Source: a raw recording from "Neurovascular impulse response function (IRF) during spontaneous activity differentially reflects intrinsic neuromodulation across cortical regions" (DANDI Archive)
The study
The authors image the dorsal cortex of awake, head-fixed mice by wide-field microscopy during spontaneous activity, and ask how neuronal activity, blood-vessel responses and neuromodulator release relate across arousal states and cortical regions.

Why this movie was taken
It is one of many resting recordings, not chosen for its content, so it may be uneventful. Female Thy1-jRGECO1a mouse, no stimulus. One of two imaged hemispheres, front up, midline at right. Four simultaneous panels of the same field, left to right: neuronal calcium (jRGECO1a dF/F, -3.8 to +12.7%), norepinephrine (GRAB-NE dF/F, -4.3 to +6.6%), total hemoglobin change (blood volume, -2.5 to +2.6 uM), deoxyhemoglobin change (-5.3 to +6.5 uM); brighter is more. These are processed, lightly smoothed change-from-baseline movies, two frames averaged (about 0.2 s per frame), 0 to 37.4 s; no motion or bleaching correction was added. Single cells are not resolved; vessel outlines or dimming in panels 1-2 can be artefacts. Black is outside the mask. Scale not recorded. Recorded separately: pupil (run median 0.40 of eye diameter) about 0.34 at first, above median from about 9 s, highest (0.58) at 25.5-28.5 s, then 0.44-0.49; whisking (run median 0.12, maximum 1.00) 0.08-0.28 in 1.5 s means.

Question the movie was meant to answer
How do calcium, norepinephrine, blood volume and deoxyhemoglobin vary over time and across the cortex, and how do they relate to each other and to arousal?

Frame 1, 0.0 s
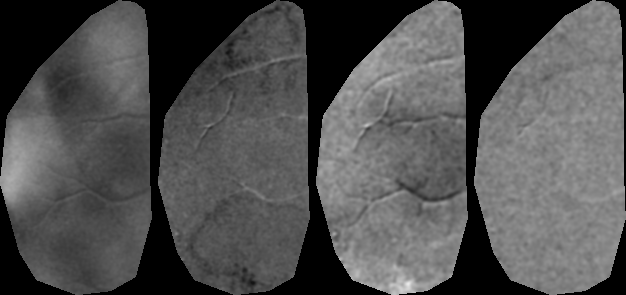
Two linked systems share this hemisphere: neurons, mainly Thy1-expressing excitatory pyramidal cells reporting pooled calcium through jRGECO1a, and the vessels that supply them. Active neurons, with interneurons and astrocytes, normally prompt arterioles to dilate about a second later, raising blood volume and usually washing out deoxyhemoglobin as oxygen delivery outpaces use. Locus coeruleus axons spread norepinephrine through the cortex, reported by GRAB-NE; in other work its release follows arousal, alters neuronal excitability and can constrict vessels. The recording asks how these processes covary, without a stimulus, as arousal changes.

The mouse starts in a relatively low-arousal state, with its pupil (about 0.34) below the run median. Norepinephrine is near or slightly below baseline and fairly even, consistent with modest locus coeruleus output. Neurons are regionally divided: calcium is high in lateral mid-cortex, probably somatosensory, moderate frontomedially, and low in an anterolateral patch and medial-central cortex. Blood volume is also lower medially and higher laterally and at the posterior edge, a partial match that one frame cannot establish as coupling. Deoxyhemoglobin is nearly uniform, so no local oxygenation change stands out. Paired light-dark vessel edges probably reflect slight brain movement, so they cannot be read as dilation.

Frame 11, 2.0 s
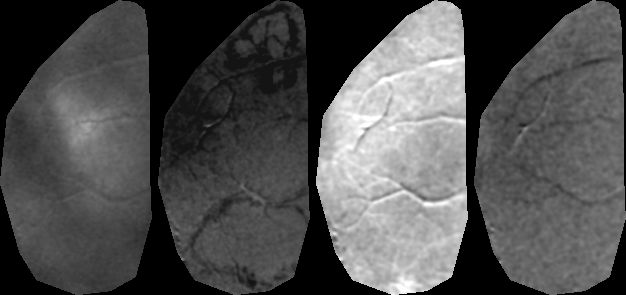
A wave-like burst of neuronal activity crosses the cortex, and the vessels answer it about a second later. Calcium flares in lateral mid-cortex and along a band reaching medial frontal cortex at about 1.0 s. It then fades laterally while the previously quiet medial-central cortex becomes active, leaving the highest calcium at that region's anterolateral border by 2.0 s. Such travelling patterns probably reflect recurrent cortical and thalamocortical excitation.

Blood volume starts to rise in anterior and lateral cortex at about 1.2-1.4 s, and in medial-central and posterior cortex at about 1.6 s, so the vessels broadly follow the order of firing. Medial-central cortex still looks poorest in blood only because it started lowest; by 2.0 s it has gained as much as the rest, about 1.5 uM. The size of the rise hardly differs between strongly and weakly active cortex, so a widespread component probably adds to local coupling. Deoxyhemoglobin falls broadly by 2.0 s, so incoming oxygenated blood is probably outpacing oxygen use.

GRAB-NE dims, most in anterior and lateral cortex. Norepinephrine may be falling while the pupil stays small, but the dimming starts with the rise in blood volume and is deepest where that rise comes first, so residual hemoglobin absorption probably explains much of it.

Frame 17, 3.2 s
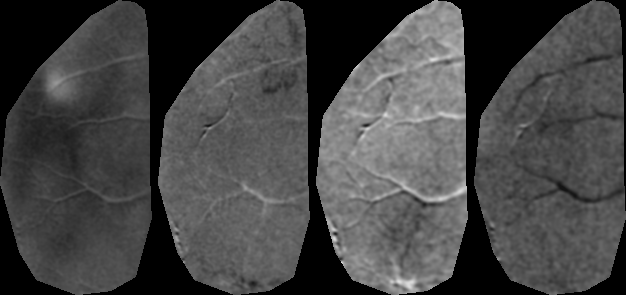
The burst ends over most of the hemisphere, and the vascular response starts to reverse. Calcium fills medial-central cortex at 2.2 s and fades there by about 2.6 s. Lateral cortex rises weakly and briefly until 2.8 s, then most of the field falls quiet. One anterolateral focus stays active and strengthens by 3.2 s, probably through local recurrent or thalamic drive.

Blood volume peaks at 2.0-2.2 s, slightly later medially than anteriorly, and falls from about 2.4 s, most in posterior medial cortex. Medial-central cortex, activated late, loses a little less than the hemisphere as a whole, but so does frontal cortex, so this is weak evidence for a delayed local vessel response. Deoxyhemoglobin stays low, and the large vessels stay dark even at 3.0 s, when motion outlines nearly vanish in blood volume. These are probably draining veins carrying better-oxygenated blood.

GRAB-NE recovers quickly between 2.6 and 3.0 s, anterior frontal cortex last. Norepinephrine may be rising, but this mirrors the fall in blood volume, which strengthens the suspicion of hemoglobin absorption.

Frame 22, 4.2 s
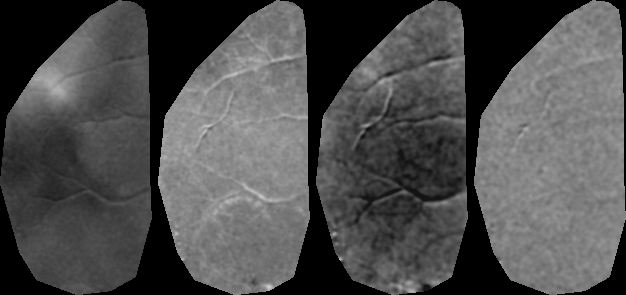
The hyperaemic response collapses across the hemisphere even as anterolateral neurons keep firing in bursts. Blood volume falls below baseline, first in posterior medial cortex and then in medial-central cortex, which is lowest by 4.2 s. That order fits the region's late activation. Anterolateral and frontal cortex, near the calcium focus, lose less blood, as sustained local activity would predict. Arterioles are probably returning to tone and overshooting after the burst.

Deoxyhemoglobin climbs back to roughly its starting level at about 4.0-4.2 s. At 3.8 s it is still about 1 uM low in tissue and almost 2 uM low in the large posterior vessel, which fades by 4.2 s. This short delay supports the draining-vein reading.

Calcium at the anterolateral focus spreads, fades at 4.0 s, then flares again. A separate lateral group activates at 3.6 s and is quiet by 4.2 s, too recently for its vascular response to be judged.

GRAB-NE rises until about 4.0 s, brightest along vessels, again mirroring blood volume. With the pupil still small, reduced hemoglobin absorption may explain much of this, although some norepinephrine release remains possible.

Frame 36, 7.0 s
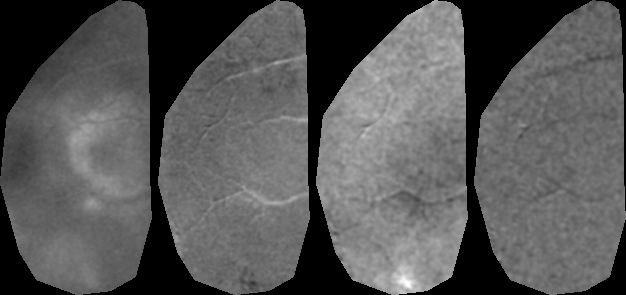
The vessels refill roughly in the order that the neurons fired. Blood volume reaches its low in medial-central cortex around 4.2-4.6 s, then rises first in anterolateral and frontal cortex by 5.2 s, about a second after the anterolateral calcium flares. Lateral neurons fire at 4.6 s and again at 5.6 s, and the rise spreads over the hemisphere, with medial-central and posterior cortex refilling later but by 7.0 s regaining about as much.

Between these flares neurons quieten over the whole hemisphere at 5.0-6.2 s. Deoxyhemoglobin overshoots its starting level by about 2 uM at 5.2-5.4 s, probably because oxygen use outlasted the fall in flow. The large posterior vessel stays brightest through 5.6 s, again lagging tissue as a draining vein would. Deoxyhemoglobin then falls to 7.0 s as fresh blood arrives.

At 7.0 s neurons light up in an arc around medial-central cortex, too late to have caused this refilling. The arc recalls the border activity at 2.0 s, suggesting a recurring route.

GRAB-NE dims first in anterolateral and frontal cortex from about 4.6-5.0 s, where blood volume rises first, strengthening the case for hemoglobin absorption.

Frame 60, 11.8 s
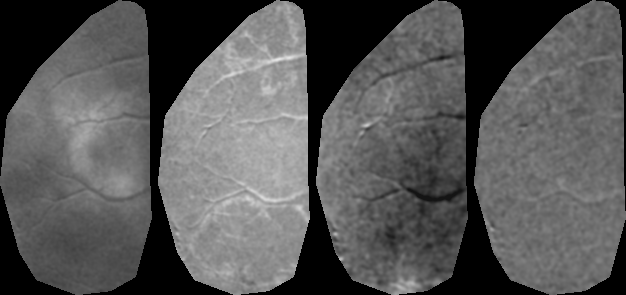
Firing and arousal both rise while blood volume falls across the hemisphere. Calcium climbs in every region between about 7 and 8.6 s, most strongly around medial-central cortex, where neurons fire again at 9.4 s. Activity then ebbs by 10.4-10.8 s, before lateral neurons flare at 11.0 s and the arc reappears by 11.8 s, the latter too recently to judge its vascular effect.

Blood volume peaks at 7.8-8.0 s, within a second of the 7.0 s arc, and deoxyhemoglobin reaches its low at 8.0-8.4 s, darkest in the large draining vessels. Both then reverse: blood volume falls about 1.5 uM by 9.8 s, first in posterior medial cortex, while deoxyhemoglobin regains roughly baseline by about 10 s. Blood volume recovers slightly at 10.0-10.6 s, soon after the 9.4 s firing, and sinks again from 11 s after firing paused, lowest in medial-central cortex. Local coupling therefore seems to continue, weakly, beneath a widespread constriction.

GRAB-NE climbs from about 8.2 s and stays high through 11.8 s, as the pupil widens past its median near 9 s. Real norepinephrine release is therefore more plausible than in earlier dips and rises, and it may be constricting vessels. The climb does not clearly lead the fall in blood volume, though, so reduced hemoglobin absorption contributes an unknown share.

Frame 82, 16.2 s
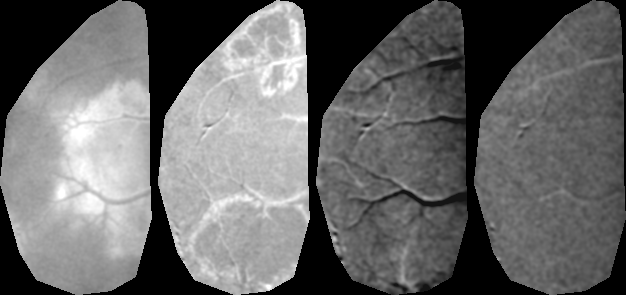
Arousal stays raised, neurons grow more active across the hemisphere, and an arc that has kept firing now erupts into the strongest calcium burst so far. Activity fills medial-central cortex at 12.4-12.8 s, then retreats to the arc, which flickers without going silent until 15.4 s. From 15.8 s firing climbs steeply, and by 16.2 s neurons fire intensely in the arc, its posterior neighbours and a small lateral focus, while calcium rises more weakly across the rest of the hemisphere, probably through recurrent or thalamic recruitment.

Blood volume recovers in medial-central cortex by 13.0-13.4 s, about a second after local firing, while less active posterior cortex sinks to its low at 13.6 s. Local coupling therefore persists at raised arousal. Deoxyhemoglobin dips modestly around 12.6-13.2 s. Blood volume rises briefly everywhere at 14.6 s, then falls broadly by 15.4 s despite the persistent arc; the 16.2 s burst is too recent to judge.

GRAB-NE brightens by more than 1% between 12.0 and 13.4 s while mean blood volume is unchanged, and climbs further to 16.0 s. Hemoglobin absorption explains this poorly, so sustained norepinephrine release is likelier as the pupil keeps widening. The looped bright pattern follows the whole-field signal and may reflect uneven sensor expression.

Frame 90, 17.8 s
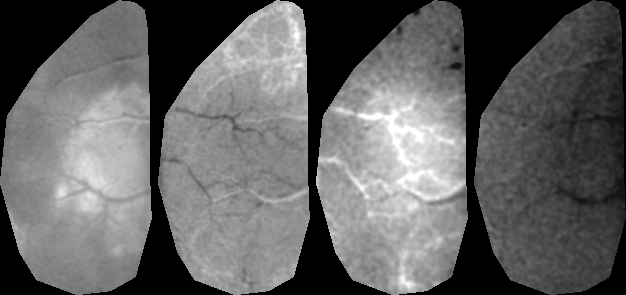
The strongest neuronal burst so far drives local arterial hyperaemia. Calcium floods medial-central cortex by 16.4-16.8 s, then subsides, with a brief anterolateral extension at 17.2 s. Blood volume starts rising over the active region at about 16.2-16.4 s, roughly half a second after firing began to climb steeply; by 17.2-17.8 s the surface vessels entering from the lateral side and branching into it brighten steeply. These are probably dilating middle cerebral artery branches, recruited partly by dilation spreading upstream from the tissue. The gain by 18 s is about 2.6 uM where neurons fired most and 1.1 uM where they fired least; frontal cortex, weakly active, gains less still.

Deoxyhemoglobin falls from about 17.0 s, most in medial-central cortex and the large posterior vessel by 17.6-17.8 s, as oxygen delivery outpaces use and the vein carries better-oxygenated blood. Coupling is clearly strong despite raised arousal, so any norepinephrine constriction does not prevent dilation.

GRAB-NE dims in mid-cortex, with dark branches matching the filling arteries, which shows residual hemoglobin absorption directly. It dims less frontally, so this local fall is poor evidence that norepinephrine release dropped.

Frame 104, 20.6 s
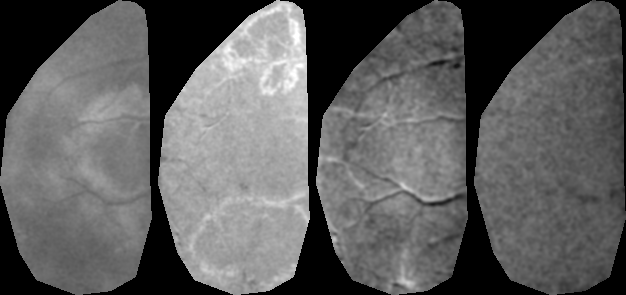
The arterial hyperaemia overshoots and then settles to a smaller level while the neurons that drove it keep firing. Arterial branches are full at 18.0-18.2 s and lose about half of their added blood by 19.0-19.2 s. From 19.4 s to 20.6 s they level off, still about 1 uM above their state before the burst. Medial-central neurons dip at 18.2 s but fire strongly again until 20.2 s, when calcium also rises briefly in anterolateral and posterior cortex; by 20.6 s only the arc stays clearly active. Blood volume remains higher over medial-central cortex throughout, so the vessels answer the burst's onset most strongly but its continuation too. Arteriolar tone probably rebounds partly, perhaps aided by norepinephrine.

Deoxyhemoglobin is lowest medially at 18.2-18.8 s and has largely recovered by 20.2 s, with the posterior vein again clearing last.

GRAB-NE regains brightness in mid-cortex, and its dark arterial branches fade as blood leaves, confirming that the dip was largely hemoglobin absorption. It stays high frontally, consistent with continuing norepinephrine release.

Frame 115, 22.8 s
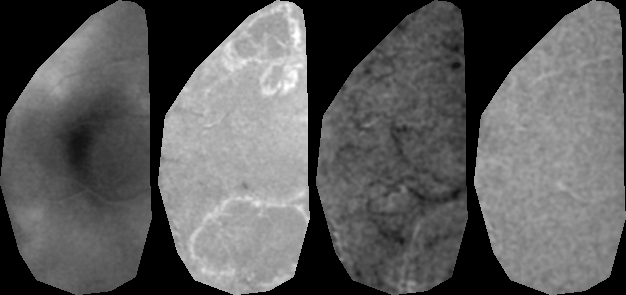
The neurons of the arc, which fired for many seconds, now fall silent, while activity ebbs across most of the hemisphere, moves to lateral cortex, and the tissue becomes less oxygenated. Lateral mid-cortex flares briefly at 21.0 s and a posterolateral patch follows at 21.6-22.0 s. From 22.0 s calcium sinks along the arc, reaching a deep trough at 22.8 s as an anterolateral focus strengthens. Blood volume is not raised there, so added blood cannot explain this local trough. The arc has probably lost excitatory drive or come under inhibition after its long firing.

Blood volume drops everywhere between 20.6 and 21.2 s, just after the firing ended; medial-central cortex loses its excess by 21.4 s, and posterolateral cortex is lowest. That cortex partly refills by 22.0-22.4 s, about a second after the lateral flare, so weak coupling is plausible. Deoxyhemoglobin rises in two steps, at 20.8-21.4 s and again from about 22.6 s, and the draining veins stand out brightest, as expected if oxygen use continues while less fresh blood arrives.

GRAB-NE peaks around 21.4 s, then eases slightly but stays high. The peak coincides with the low in blood volume, so absorption enlarges it, but norepinephrine release probably persists.

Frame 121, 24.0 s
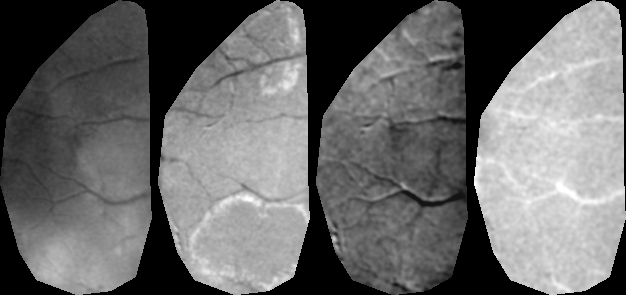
The cortex becomes markedly less oxygenated as neuronal activity ebbs, then firing restarts in medial-central and posterior cortex. The anterolateral neurons peak at 23.0 s, together with a small frontomedial group, then quieten by 23.4 s. The arc's trough deepens again at 23.6 s, when calcium across the hemisphere is also at its lowest for many seconds. By 24.0 s medial-central neurons have recovered and posterior cortex is the most active region, while lateral cortex is quiet.

Deoxyhemoglobin climbs steeply from about 22.8 to 23.6 s throughout the tissue, then levels off, while the draining veins keep rising and stand out most. The climb accompanies falling firing, low blood volume and a lull in whisking. Reduced inflow as drive to the vessels weakens is therefore a likely cause, with norepinephrine tone or shallower breathing as possible additions; neither flow nor breathing is measured. In awake mice, breathing changes alone can shift cortical oxygenation (PMC6893036). Blood volume recovers slightly in frontal and anterolateral cortex from 23.4 s, a plausible weak answer to the 23.0 s flare, while medial-central cortex stays low.

GRAB-NE eases, especially frontally, as blood volume rises there, so hemoglobin absorption may explain part of the dip. Slight brain movement sharpens the vessel edges, which do not show dilation.

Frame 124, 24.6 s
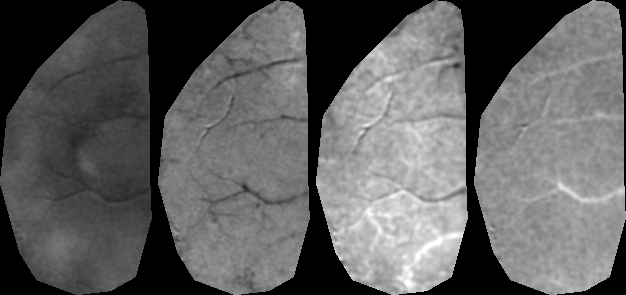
Posterior arteries now dilate, ending the low-oxygen phase as fresh blood reaches the cortex. Blood volume rises modestly at 24.2-24.4 s and then steeply across the hemisphere by 24.6 s, most strongly in posterior cortex, where neurons were most active at 24.0 s. Branches there fill without a matching deoxyhemoglobin signal, which marks them as probable arteries. Neurovascular coupling fits this place and timing, but the rise also includes quieter frontal cortex, so a widespread arousal-related or systemic drive may contribute.

Deoxyhemoglobin falls steeply in tissue after 24.2 s, while the large posterior vein stays deoxygenated, again lagging as draining blood would.

Neurons quieten over most of the hemisphere by 24.4 s. A small focus persists on the lateral border of medial-central cortex, part of the former arc, with weak activity remaining posterolaterally.

GRAB-NE dims everywhere and its loops fade as blood volume rises. Hemoglobin absorption probably explains much of this, so it does not establish a fall in norepinephrine release.

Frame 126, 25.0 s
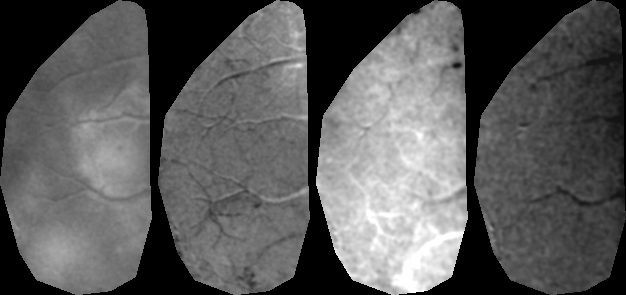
Fresh arterial blood now sweeps through the hemisphere, and the cortex swings from deoxygenated to well oxygenated within about half a second. Blood volume keeps rising, most in posterior and medial-central cortex and in the large posterior artery, while branches serving medial-central cortex fill; frontal cortex gains little more. Deoxyhemoglobin falls steeply everywhere, lowest along the medial edge. The main veins pass from brighter than tissue at 24.6 s to darker by 25.0 s, as expected when better-oxygenated blood reaches them, though easing brain movement may sharpen the switch.

Medial-central neurons rise slightly at 24.8 s and strongly by 25.0 s, with posterolateral neurons also active. This renewed firing follows the dilation, so it cannot have started it. The earlier posterior and medial-central burst at 24.0 s can have, because the blood gain is largest where that burst was strongest. The smaller rise in quiet frontal cortex, and the pupil nearing its highest values, leave room for a widespread arousal-related or systemic drive.

GRAB-NE dims at 24.8 s, with dark posterior branches matching filled arteries, then partly recovers and brightens frontomedially although blood volume has not fallen there. Local norepinephrine release is possible, but movement prevents certainty.

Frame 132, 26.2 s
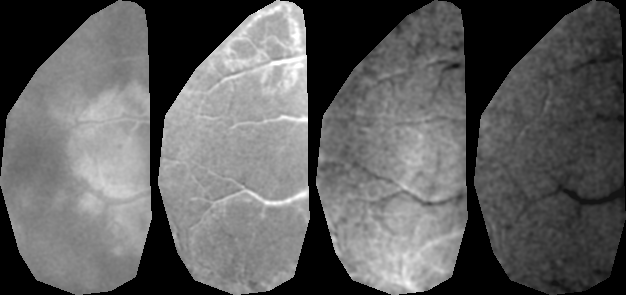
The hyperaemia peaks at about 25.2 s and then collapses, fastest by 26.0 s, as arousal reaches its maximum and medial-central neurons keep firing. Calcium fills that region by 25.4 s and stays high, with a patch on its posterior border active too, while posterolateral neurons quieten by 25.6 s and lateral mid-cortex is quietest at 26.2 s. Frontal and lateral cortex lose the most blood; medial-central and posterior cortex retain more, so local activity probably sustains some dilation against a widespread constriction.

Deoxyhemoglobin stays low and the main posterior vein remains dark, so the blood being lost is mainly oxygenated and the veins still drain the earlier inflow. Paired vessel edges in blood volume around 25.8 s reflect brain movement.

GRAB-NE brightens steeply after 25.8 s, most in the frontal loops. The peak pupil makes norepinephrine release plausible, and it could drive constriction, but the brightening mirrors blood loss and follows veins low in deoxyhemoglobin, so reduced absorption contributes too.

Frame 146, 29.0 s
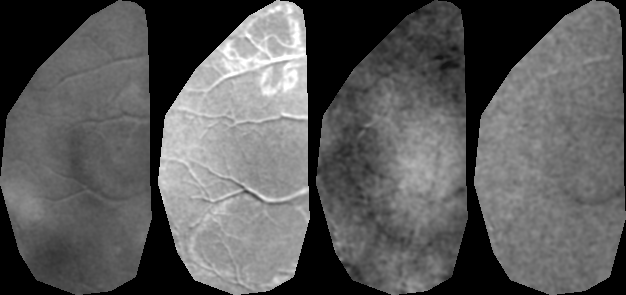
Medial-central neurons fire a prolonged burst and then fall silent abruptly, and the hyperaemia they sustained starts to collapse about half a second later. Calcium peaks at 27.0-27.4 s, strongest along the region's posterior edge, and by 28.0 s persists most at the anterolateral border. By 28.6 s the region no longer stands out, and calcium falls across the hemisphere as whisking lulls and the pupil begins to leave its peak. Blood volume was already high at 28.0 s and rose little more, so absorption cannot explain this collapse; excitatory drive probably ended or inhibition took over. By 29.0 s the former arc is in a trough and a posterolateral focus is activating.

Blood volume builds over medial-central cortex until 28.2-28.4 s, about a second behind firing, while frontal and lateral cortex stay low, so local coupling outweighs a probably widespread constriction there. From 28.6 to 29.0 s blood volume drops by about 1 uM everywhere, leaving medial-central cortex still richest. Deoxyhemoglobin climbs broadly, fastest after 28.6 s, with the posterior vein clearing late.

GRAB-NE rises by 29.0 s, especially laterally, but remains dimmer over blood-rich medial-central cortex. Hemoglobin absorption shapes this pattern and its rise as blood leaves, although continued norepinephrine release is plausible.

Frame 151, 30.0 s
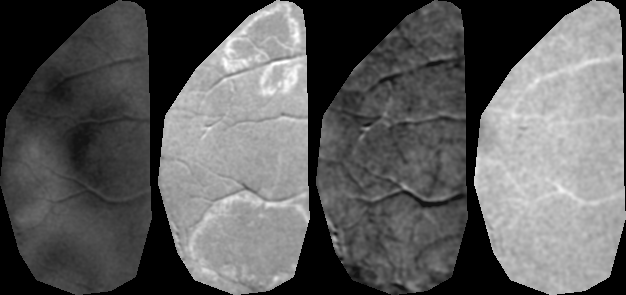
The medial-central hyperaemia finishes collapsing after its neurons fall silent, and the cortex rapidly becomes less oxygenated. Blood volume keeps draining from medial-central cortex, whose excess over its surroundings shrinks from about 1.5 uM at 29.0 s to nearly nothing by 29.6-29.8 s, trailing the calcium collapse as coupling predicts. Frontal and lateral cortex stay low, so arteriolar tone is probably high everywhere.

Deoxyhemoglobin climbs throughout and fast to 30.0 s, as oxygen use probably outlasts inflow. In the posterior vein, lateral tributaries turn deoxygenated by 29.4 s while the medial trunk stays dark, then brightens by 29.8 s. This order fits drainage toward the midline sinus, although brain movement sharpens the edges.

Posterolateral activity spreads to lateral mid-cortex by 29.6 s, and a frontomedial group fires briefly at 29.2-29.4 s. Calcium otherwise sinks broadly while whisking lulls, deepest along the former arc, where falling blood volume cannot explain the trough. As at 23-24 s, deoxygenation accompanies fading activity, consistent with a weaker drive to the vessels.

GRAB-NE stays high but evens out as medial-central blood leaves. It eases laterally without added blood, so norepinephrine may be declining as the pupil shrinks from its peak.

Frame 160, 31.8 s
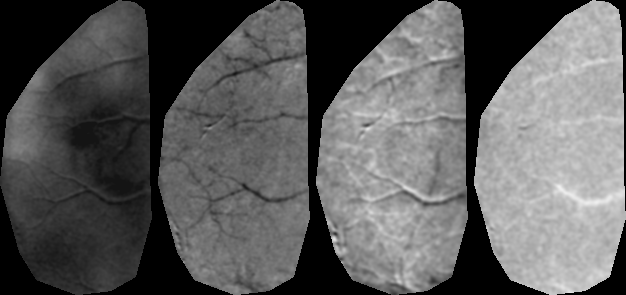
The hemisphere reaches a deoxygenated extreme as firing sinks to its lowest, then fresh blood floods back. Blood volume is lowest at 30.4 s, begins rising by 31.2 s and climbs steeply by 31.8 s. Deoxyhemoglobin peaks near 30.8-31.0 s in tissue and stays high in veins until about 31.4 s, then falls abruptly, with the posterior vein again draining late.

Calcium is at or near its minimum over most of the hemisphere at 30.6-31.2 s, and medial-central neurons sink into a trough, deepest at 31.0-31.2 s. The trough begins to ease as blood rises, so hemoglobin absorption cannot explain it. Deoxygenation again coincides with quiet neurons and little whisking, which fits weak vascular drive or a breathing change better than extra oxygen use.

Lateral neurons fire from 31.2 s, spreading anterolaterally by 31.8 s, too late to have started the refilling. The rise is nearly uniform, 1.4-2 uM even in quiet frontal and medial-central cortex, and matches local calcium poorly. A systemic drive or widespread release from constriction is therefore likely.

GRAB-NE dims strongly and its loops vanish. Norepinephrine may be falling, consistent with the pupil being below its peak, and would relax arterioles. Returning blood absorbs the signal and can account for most of the fast drop, so its share is uncertain.

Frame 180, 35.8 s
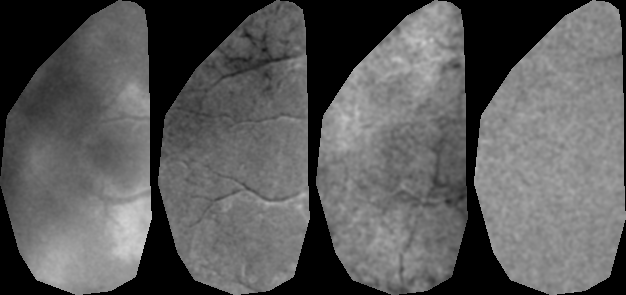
Blood delivery shifts from a hemisphere-wide surge to the anterolateral and frontal cortex, where neurons fire in this interval. Blood volume peaks near 32.4-32.6 s as deoxyhemoglobin settles back to roughly baseline. Lateral neurons flare strongly at 32.6-33.4 s, anterolateral and frontal neurons follow at 33.2-33.8 s, and lateral foci flare again at 34.4 and 35.4 s. Blood volume stays high in these regions through 35.2 s while it drains from medial-central and posterior cortex, as local coupling predicts. A posterior branch without a deoxyhemoglobin signal, probably an artery, darkens while nearby tissue is still blood-rich, suggesting that arterial constriction leads the local blood loss.

The medial-central trough shallows slowly. Calcium then rises abruptly and widely by 35.8 s, strongest in posterior medial cortex, too recently to judge its vascular effect.

GRAB-NE shows dark frontal branches where blood volume is raised without added deoxyhemoglobin, probably filled arteries absorbing the signal; the long transverse vessel beside them has lost deoxyhemoglobin, which marks it as a vein. GRAB-NE recovers only modestly in medial-central cortex as blood leaves, so norepinephrine probably has fallen from its earlier high.

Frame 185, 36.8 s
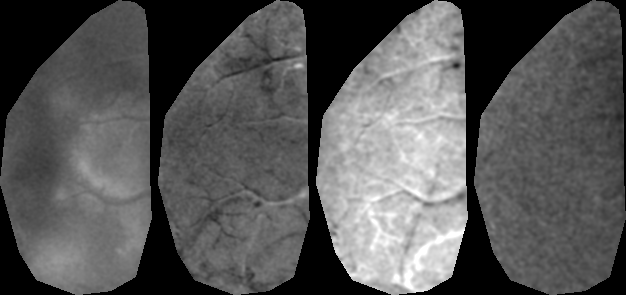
A synchronized burst of medial-central and posterior neurons is followed within a second by strong arterial hyperaemia. Medial-central cortex, recently in its trough, fills abruptly with calcium by 36.0 s, alongside posteromedial and posterolateral cortex. Firing eases from 36.2-36.4 s, leaving the arc on the posterolateral border of medial-central cortex most active, while lateral and frontal cortex stay quiet.

Blood volume remains low there until about 36.2 s, then climbs. Posterior branches and the large posteromedial artery stand out by 36.6 s and brighten steeply by 36.8 s. The gain is largest where neurons fired and smaller frontally, so local coupling probably dominates, perhaps aided by dilation conducted upstream. Deoxyhemoglobin eases from 36.0 s and falls broadly from 36.4 s as fresh blood outpaces oxygen use.

GRAB-NE jumps by about 2% at 36.0 s across the whole hemisphere, including quiet frontal cortex, before blood volume changes, and holds until 36.4 s. Neither absorption nor local firing explains this, so a brief, widespread norepinephrine release is plausible as pupil and whisking rise again. It later dims, with dark posterior branches matching filled arteries, so hemoglobin absorption again explains much of the fall.

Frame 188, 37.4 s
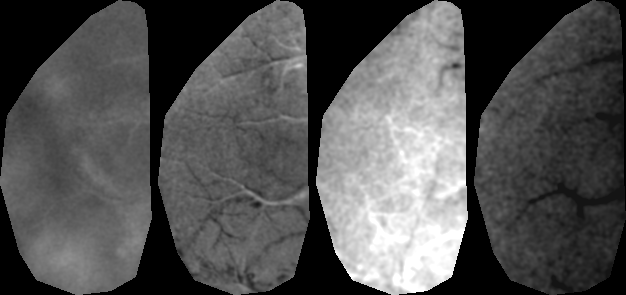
Oxygen-rich blood now passes through the activated tissue and into its veins, completing the vascular response to the medial-central and posterior burst. Deoxyhemoglobin falls steeply, more medially than laterally. The large posterior vein shows no change of its own at 36.6-36.8 s, then drops below the surrounding tissue at 37.0 s along its lateral bend and medial trunk together, darkening further at 37.2 s. This lag behind tissue again fits a vessel that drains it. Its apparent thickening at 37.4 s is more probably the growing oxygenation change than dilation.

Blood volume levels off after 37.0 s and stays highest in posterior and medial-central cortex at 37.4 s, although the arc, still firing at 37.2 s, is fading. Posterolateral neurons remain active and an anterolateral focus appears, too late to judge its vascular effect.

GRAB-NE dims until 37.2 s along filled arterial branches, mainly hemoglobin absorption. It brightens by 37.4 s without any loss of blood, but brain movement outlines the veins then, so norepinephrine release is unresolved. The transverse frontal vein also loses deoxyhemoglobin.

